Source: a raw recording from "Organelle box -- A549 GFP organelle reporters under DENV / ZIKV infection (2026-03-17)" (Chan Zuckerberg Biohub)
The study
Live human lung adenocarcinoma cells (A549), each well carrying one GFP-tagged organelle marker, were filmed in 3D on a spinning-disk confocal in two uninfected wells, a dengue-infected well and a Zika-infected well. With this marker there are 9 dengue fields, 8 Zika fields and 18 uninfected fields. Fields of one well may overlap and are not independent replicates.

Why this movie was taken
It is one dengue field (well C1) of that collection, made to follow organelles over time with and without infection; it was not chosen for what it shows. Left: GFP-tagged NPM1, a nucleolus marker, as a maximum projection that may not span the cells' whole depth, shown with gamma 0.7; the brightest parts can saturate. Right: label-free phase reconstructed from brightfield, one plane of the same field. There are 5 frames, at 0, 6, 12, 18 and 24 h after the first; filming began a few hours after virus was added, dose not given. Scale 0.353 µm per pixel. No channel reports which cells are infected. Cells can move, divide or detach unseen between frames. Bleaching, drift and focus are uncorrected.

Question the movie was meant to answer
In a well given dengue virus, do the NPM1 signal and the cells' shape, number or texture change over 24 h, and if so, how does this compare with uninfected wells?

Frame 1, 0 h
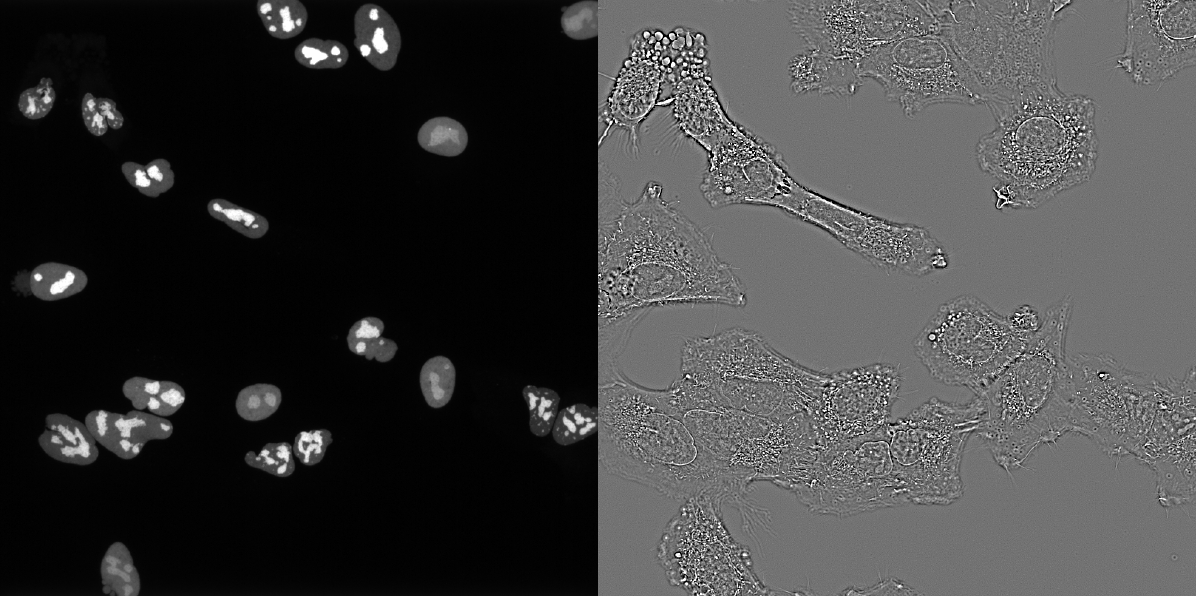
These A549 lung carcinoma cells carry GFP-tagged NPM1, which concentrates in the granular component, the outer nucleolar region where ribosomal subunits mature. From other work, NPM1 pentamers condense there with rRNA and ribosomal proteins, exchange with the nucleoplasm, and disperse when rRNA synthesis is inhibited, so their distribution reports nucleolar state. Dengue copies its RNA on ER membranes, but its capsid and NS5 proteins can enter nuclei, and capsid can reach nucleoli; the movie asks whether this, or general infection stress, disturbs NPM1 or the cells.

Most of the roughly twenty nuclei now hold NPM1 in a few compact or branching nucleoli far brighter than the nucleoplasm, consistent with active ribosome production. Close pairs of small nuclei with ramified nucleoli are probably recent daughters still fusing their nucleoli. A few rounded, smooth nuclei differ: their nucleoli barely exceed a relatively bright nucleoplasm, suggesting NPM1 is partly dispersed rather than just weakly expressed. Stress, infection or clonal variation could explain this, and nothing here marks infection. Several nuclei are lobed, which is not specific to virus.

Phase shows spread, attached cells with open space between them, plus a narrow chain with a cluster of vesicles or blebs at one end. This early state is a baseline only within infection, since virus was added hours before.

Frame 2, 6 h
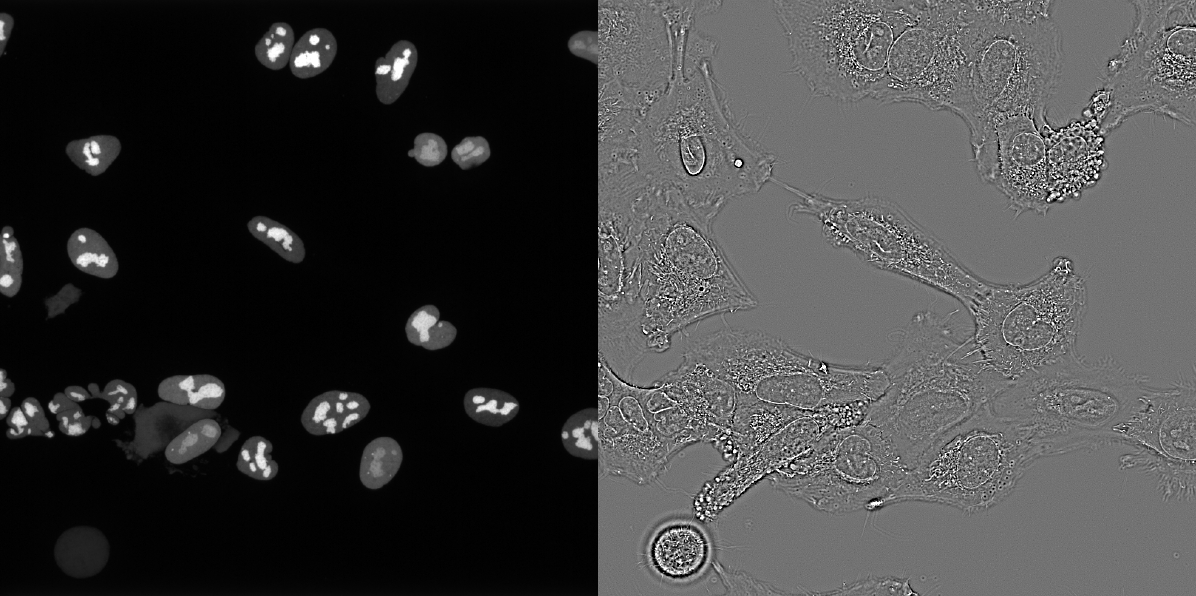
Nucleoli stay intact in most cells while at least one cell probably divides. A nucleus with weak nucleoli is replaced by two smaller neighbours that also concentrate NPM1 poorly. If these are its daughters, the trait passed through division, so stable clonal variation now looks more likely than partial dispersal by stress or infection.

One cell has rounded up, and its NPM1 spreads evenly through it with no nucleoli. Mitosis would do this, because CDK1 phosphorylation shuts down rRNA synthesis and disassembles nucleoli, but no chromosomes or spindle are resolved, so death is also possible. Near the field's edge, nuclei have become multilobed, with micronucleus-like fragments. Their sharp nucleoli and the still-spread cells in phase argue against apoptosis; faulty chromosome segregation is a likelier guess.

Beside them, faint NPM1 fills a whole cell body with a frayed margin, partly overlain by a narrow, granular cell. Its darker centre coincides with a patch of granular organelles in phase, not with a visible nuclear outline. The cell may carry mislocalised NPM1 with its nucleus hidden under the neighbour, or it may have lost its nucleus; leakage from the sharply bounded nuclei nearby fits less well. There is no field-wide loss of nucleoli or cells, and none of this is specific to dengue.

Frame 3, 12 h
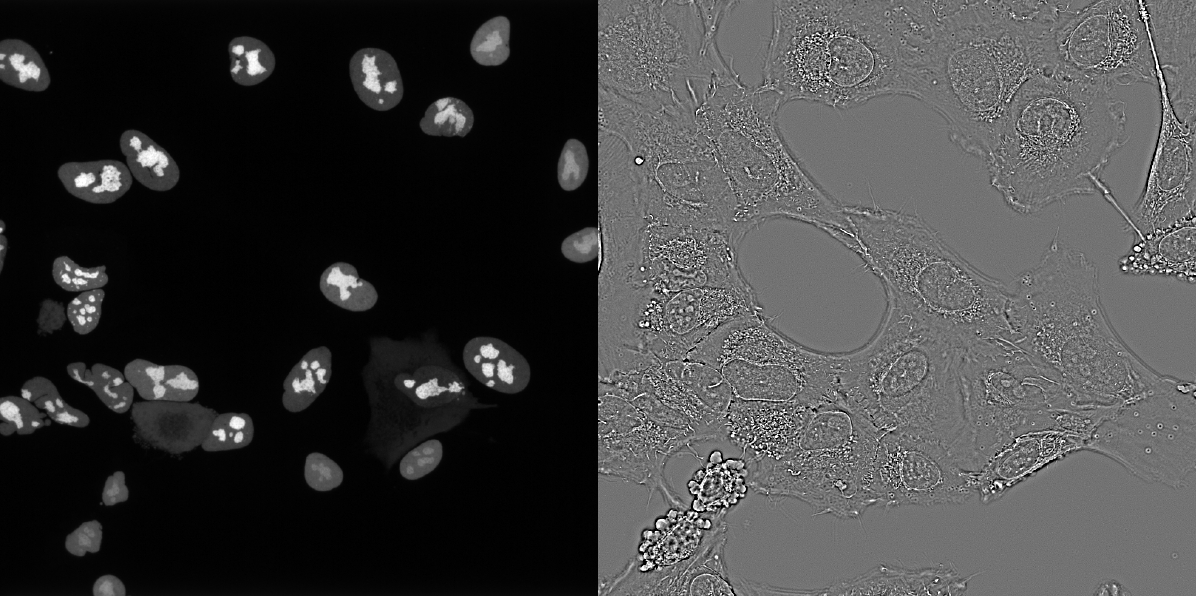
The population keeps growing and spreading rather than dying: cells now join around a rounded gap, and nucleoli remain sharp in most nuclei. Two touching nuclei contain many small nucleoli plus scattered NPM1 specks, as expected when nucleoli re-form after mitosis, so they are probably recent daughters. Where the round cell sat, two heavily blebbed cells hold small nuclei with weak nucleoli. Division could explain this, but they may instead include the narrow granular cell, which also had weak nucleoli; early death is possible too.

The cell with faint NPM1-GFP throughout its body is now uncovered, and phase shows no nuclear outline in it. Its darker centre is a packed patch of granular organelles that excludes the protein, so it may be a cell fragment without a nucleus. A second cell has newly filled its cytoplasm with faint signal, while its misshapen nucleus keeps sharp nucleoli in an unusually dim nucleoplasm. Nuclear-envelope rupture would fit; so would incomplete return of NPM1 to the nucleus after a recent mitosis. Lobed nuclei persist nearby with sharp nucleoli, further weakening apoptosis. None of this identifies dengue.

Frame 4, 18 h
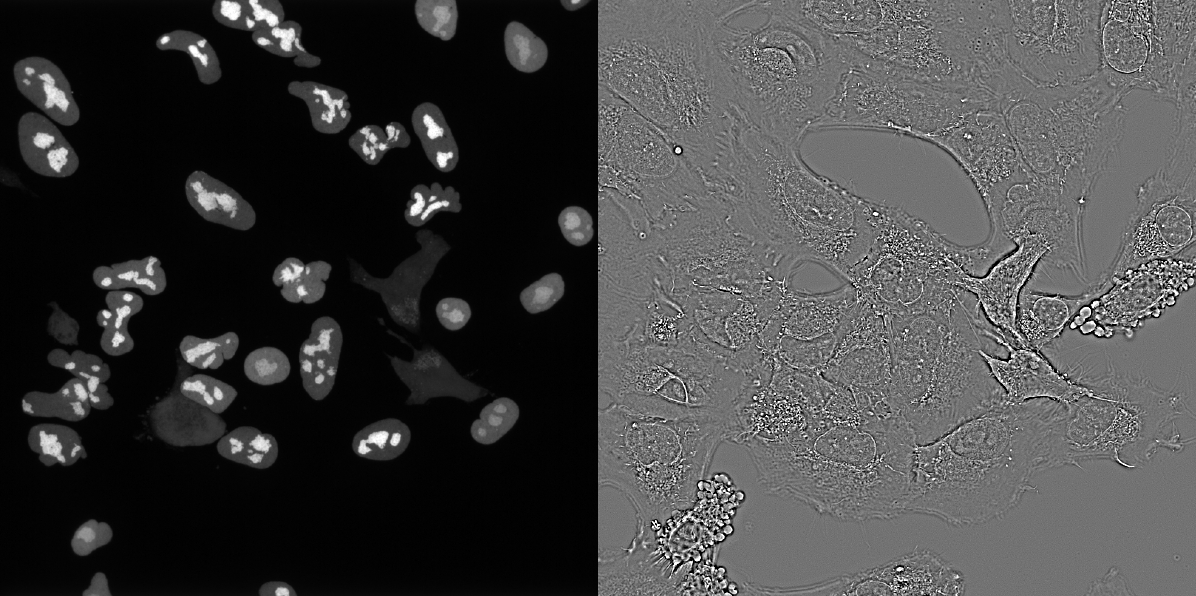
Cell division continues while nuclear deformation spreads and nucleoli survive. Where one cell had filled its cytoplasm with NPM1-GFP, there are now two angular cells of similar size with faint NPM1 throughout. Each holds a cluster of fine NPM1 specks, and the clusters face each other across the boundary. That mirror arrangement fits daughters soon after mitosis, when prenucleolar bodies gather nucleolar proteins before nucleoli re-form in G1 [PMC9576876]; two declining cells remain possible. Uninfected fields contain similar paired cells with speckled nuclei and faint cytoplasmic NPM1.

The pair I took for recent daughters now holds fewer, larger nucleoli and no specks, supporting nucleolar fusion after mitosis. Both nuclei also became strongly lobed as they grew, so faulty chromosome segregation alone, which I favoured at 6 h, no longer explains lobing well; pulling by the cytoskeleton or a weak lamina could contribute. Several other nuclei are now folded too, yet NPM1 stays condensed.

The long-lived cell with diffuse NPM1 persists, still without a nuclear outline in phase. Elsewhere the cells shrink their gaps and more nuclei occupy the field, through division, migration or both. Blebbed cells remain, but death is not widespread. Infection remains unproven.

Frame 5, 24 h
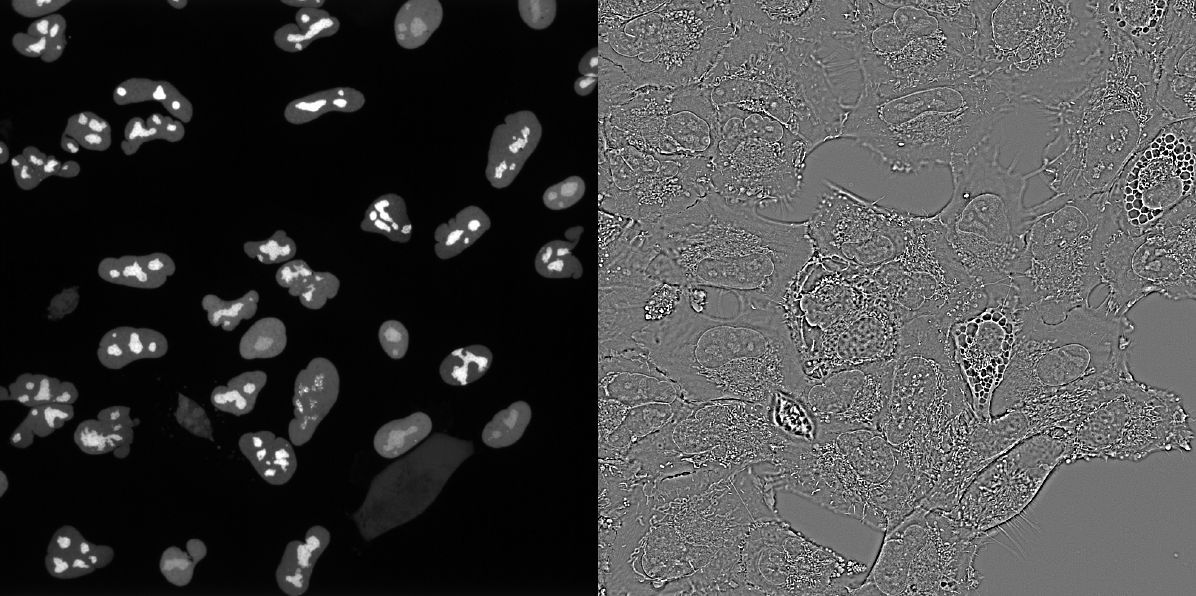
The population stays mostly attached with condensed nucleoli, but individual cells now diverge. One large nucleus has lost its compact nucleoli for clusters of NPM1 specks in a slightly brighter nucleoplasm. Late G2 or prophase disassembly fits its size, about 330 µm² and the largest here; disrupted rRNA synthesis is the alternative, and later frames would be needed to decide.

Cells with large vacuoles packed around the nucleus have appeared, two clearly and a third cut by the field's edge. The two complete nuclei are small, at 105 to 118 µm², and smooth with weak nucleoli, as in the earlier blebbed cells, which are no longer evident. That link suggests a vulnerable subgroup, perhaps with swollen endosomes or ER. Zika virus vacuolates muscle cells [PMC7508361], but other stress can do the same.

The long-lived cell with diffuse NPM1 is probably now the shrunken, granular remnant at its site, which fits decline. Elsewhere a different, large, spread cell has diffuse NPM1 and no nucleoli. Its organelles radiate from one centre, and fine fibres run from its free edge as if it were retracting. Early mitosis would fit, although no chromosomes are resolved; a nucleus that fails to concentrate NPM1 is the alternative. The speckled pair cannot be followed, but nearby nuclei have sharp nucleoli. Lobed nuclei keep bright nucleoli. None of this can be attributed to dengue.

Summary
NPM1 condenses with rRNA and ribosomal proteins in the nucleolar granular component, so its distribution reports nucleolar organisation, though not ribosome output directly. At 0 h, about twenty nuclei were visible, mostly with bright, compact or branching nucleoli; about a quarter already had weak ones. At 6 h, one rounded cell held diffuse NPM1, consistent with mitosis, and multilobed nuclei appeared near an edge. By 12 h, paired nuclei carried many small nucleoli and specks; by 18 h, what were probably the same nuclei had fewer, larger nucleoli, fitting fusion after division. Also at 18 h, two facing cells held clustered fine NPM1 specks and faint cytoplasmic signal, probably daughters rebuilding nucleoli. Lobed nuclei became more numerous by 18 and 24 h, yet NPM1 stayed condensed.

Meanwhile the cells spread and filled gaps, reaching roughly 35 nuclei at 24 h through division, migration or both. A minority declined or changed: some blebbed at 12 and 18 h, and at 24 h at least two were vacuolated, a faint cell had shrunk to a granular remnant, and one large nucleus held speckled NPM1. Six-hour gaps make most lineages uncertain.

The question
In this dengue-well field, nuclei increase from about twenty at 0 h to roughly 35 at 24 h, and cells become more crowded. Most nuclei keep condensed NPM1 in every frame. Weak-nucleolus nuclei make up 24% at 0 h and 27% at 24 h, and nucleoplasmic signal in the other nuclei stays nearly level, so no NPM1 loss is evident; gamma and saturation limit any finer claim. Indented or lobed nuclei go from 6 of 17 complete nuclei at 0 h to 4 of 19 at 6 h and 14 of 32 at 24 h, a modest rise because automated outlines sometimes merge neighbours.

Compared with one other dengue field and four uninfected fields from two wells, little here stands out. Nuclei increased 1.8-fold in both dengue fields and 1.8- to 3.1-fold in the uninfected ones. At 24 h, uninfected fields had 26 to 56% indented nuclei and 11 to 37% weak-nucleolus nuclei, against 44% and 27% here. Blebbed cells, diffuse-NPM1 cells and daughters with speckled nuclei also occur without virus. Growth at the low end hints at slower crowding but cannot be tested with one dengue well and overlapping fields. Infected cells are unmarked, filming began after virus was added, and the contrast is limited to these fields, so an effect confined to a few cells could be missed.

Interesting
Nuclei become lobed while nucleoli persist, and many weak-nucleolus nuclei stay smooth, with exceptions. Uninfected fields show lobing too, so it is probably a feature of these A549 cells as they crowd and divide, not a dengue effect. A weak lamina, cytoskeletal forces or segregation errors could deform nuclei. I am fairly sure of the lobing, unsure of its cause. Blind shape scoring across all fields, lamin staining and actin or microtubule inhibitors would test this.

At 24 h, both clearly vacuolated cells have small, smooth nuclei with weak nucleoli. Weak nucleoli are present at 0 h and in uninfected fields, where some blebbed cells have them too, so a pre-existing subclone may be vulnerable to stress. Two cells, plus one at the edge, make this tentative, and vesicle-bearing cells at 0 h had bright nucleoli. Tracking at short intervals, with endosome and ER markers and dengue NS3 or dsRNA staining, could separate infection from other stress.

A few cells hold NPM1-GFP throughout the cytoplasm, and they are probably not one kind. The facing speckled pair at 18 h fits mitotic exit. The spread cell at 24 h may be in early mitosis. The cell seen from 6 to 18 h shows no nuclear outline in phase from 12 h, when it is uncovered, and may be a dying fragment. I am sure of the distribution, less sure of each cause. A chromatin marker, minutes-scale imaging and a nuclear-import reporter would separate these.

